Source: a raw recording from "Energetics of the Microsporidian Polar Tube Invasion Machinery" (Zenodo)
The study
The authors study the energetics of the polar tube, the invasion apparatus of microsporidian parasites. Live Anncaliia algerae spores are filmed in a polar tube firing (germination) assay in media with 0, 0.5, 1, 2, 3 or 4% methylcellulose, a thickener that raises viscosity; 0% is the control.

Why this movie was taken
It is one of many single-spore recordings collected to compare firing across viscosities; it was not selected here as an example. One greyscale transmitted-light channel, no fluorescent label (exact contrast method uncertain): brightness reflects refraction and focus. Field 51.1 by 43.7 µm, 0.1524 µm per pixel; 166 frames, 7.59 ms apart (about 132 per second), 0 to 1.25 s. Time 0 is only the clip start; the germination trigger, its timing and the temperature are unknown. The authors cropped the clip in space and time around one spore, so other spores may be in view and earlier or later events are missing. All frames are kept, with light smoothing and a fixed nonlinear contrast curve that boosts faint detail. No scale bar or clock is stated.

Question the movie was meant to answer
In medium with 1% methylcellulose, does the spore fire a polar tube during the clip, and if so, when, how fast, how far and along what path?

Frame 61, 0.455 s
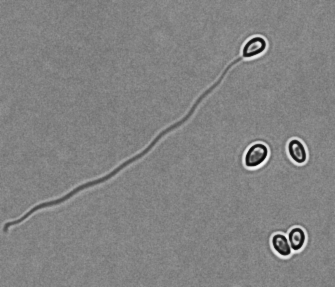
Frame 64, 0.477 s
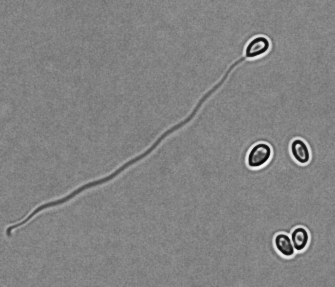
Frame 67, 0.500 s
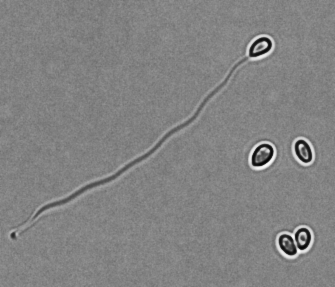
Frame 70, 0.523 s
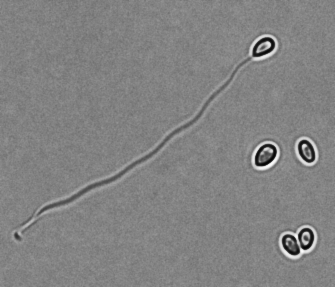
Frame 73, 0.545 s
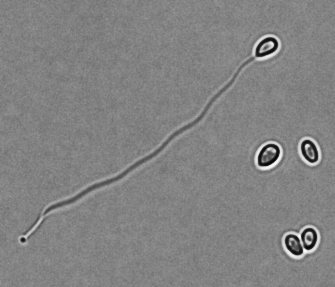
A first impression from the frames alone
The fired spore keeps losing its grey inner body after the tube has almost stopped, inside an unchanged outline. The grey body, which fills much of the spore before firing, shrinks toward a small dark remnant. The summary puts the loss between 0.455 and 1.250 s at over 40%, while the tube gains only about 2 µm and a neighbour's interior barely changes. Extension and emptying therefore look uncoupled late in firing. Since the outline stays constant, something must replace the lost volume, such as a swelling posterior vacuole or water entry (inference). The late contents could enter the tube by displacing or compacting what is already there. Alternatively the body could lose optical density, or rotate, without leaving. Individual notes called the late fading uncertain, so the trend needs quantifying.

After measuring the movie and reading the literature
Fired spore's interior keeps changing late in firing
In one filmed parasite spore the grey body inside went on shrinking while the infection tube added its last 3 of 49 micrometres and, very slightly, after it stopped, with the shell keeping its size; whether material left the spore or only lost contrast is untested.

A microsporidian spore fires a coiled tube and then sends its living contents through it. The first reader noticed that the grey body inside this spore kept fading late in firing, while the tube had almost stopped and the shell kept its size.

What cannot be tested comes first. Whether material leaves needs labelled contents and a labelled vacuole, which these movies lack. The one proxy available, tube darkness, does not rise to match.

The fading itself is there, in the one fired spore. Dark interior pixels fall from 39 before firing to 18.5 around frame 61 and 9.4 at the end. The interpolated dark area halves, 0.45 to 0.22 um2, while a whole neighbour stays at 1.77. That neighbour loses 11% at the strictest threshold, and both neighbours visible throughout drift slightly the same way. The fired spore's ring and halo, which respond to focus, are steady over this period, and its outline does not shrink.

The 'uncoupled' part needs trimming. The tube grows from 46.2 to 49.1 um until about frame 97, and most late fading falls in that interval. Over frames 113-166, with tube and field still, the fired core brightens at 11.5 grey levels per second against 2-3 in neighbours. In shorter windows the intervals overlap, and the change is only a few pixels. A rough estimate (inference) puts the lost volume within a few-fold of what the new tube holds, so no paradox is shown.

Of five other movies opened, one shows a clear continued late change with a flat neighbour, though its tube end still seems to lengthen early in that period and its length was not measured. One is weak, one runs the other way, one is spoiled by focus drift and one was not measured. The spoiled movie warns that focus alone can change interiors strongly.

The likeliest explanation is the known late stage of germination. In this species dyed nuclei leave about half a second after firing begins and the tube is then static for about 0.8 s (PMC7526891). The source paper reports vacuole growth of about 0.35 um3 and largely empty germinated spores (PMC10942582). In another movie the tube stays thick until a droplet has emerged and is thin afterwards. Transfer and replacement by the vacuole remain inferred; loss of contrast or a roll of the spore is not excluded, and no droplet appears in this clip.

The passages I read do not plot interior darkness over time. What is left as new is an unlabelled time course in one spore of a known process.

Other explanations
1. Contents stay but lose contrast, by dilution, swelling or rearrangement (about 0.2). For: no droplet, no tube gain, nuclei are known to rearrange inside the spore. Against: nothing direct.
2. Focus, tilt or roll of the fired spore as the main cause (about 0.15). For: focus alone changes interiors strongly in 0% Spore 13; both whole neighbours drift in the same direction as the fired spore, though less; the fitted axis turns about 1-2 degrees; roll would be invisible. Against: steady ring and halo after f61; core change after f61 is 2.6 and 12 times that of the two neighbours; the slope persists over f113-166 with no field drift.
3. Extension and emptying not uncoupled (compatible with the best explanation). Treating the dark area as a round body (inference), 0.45 to 0.22 um2 is about 0.15 um3; 3 um of new tube 120-200 nm wide holds 0.03-0.1 um3, and slight widening of the tube could hold the rest. No volume mismatch is shown.
4. Aborted germination with a short tube (49 um against about 100 um on average): possible; the clip is too short to say.

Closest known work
Nearest opened: PMC7526891 (in part). Same species, live: nuclei leave about 500 ms after firing starts, static phase 790 ms, then cargo emerges. Same timing; it follows dyed nuclei, not unlabelled interior darkness. What is left as new is only the unlabelled interior time course at 7.6 ms in one spore.
PMC10942582 (source, in part): fixed-stage reconstructions of emptying and vacuole growth. PMC10865828 (in part): Nosema bombycis, electron microscopy; the vacuole gradually expands, presses contents into the tube and stays in the empty coat; tubes 80-110 nm without vesicles, 120-205 nm with. PMC10931468 (in part): Vairimorpha necatrix, stasis during sporoplasm passage, filled and empty tubes differ in diameter. PMC10381864 (review, in part): vacuole swelling by water entry. Troemel and Becnel 2015 (live vacuole expansion in E. aedis) may be closer still; known only as cited in a check, not opened.

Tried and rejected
First other-movie crops were misplaced, redone. First masks for Spores 8 and 9 fell partly outside the spore or lost it to drift, replaced. One batch stopped on an empty mask for Spore 9. First tube tracing broke at the faint hook, redone with drift-aligned averages. Tube darkness as sink: no matching gain. Spore shrinkage: rejected, area constant to +2%. Field drift (48 px, f45-111): rejected as sole cause, the trend continues when the field is still. Processing: thresholds act on contrast-curved, lightly smoothed single-plane images; there is no projection, my averages were over short frame bins, and the same processing was applied to neighbours, so it cannot alone make a fired-spore-only trend. It can distort the size of the loss, and the remnant is close to the resolution limit. Darkness was not treated as mass.

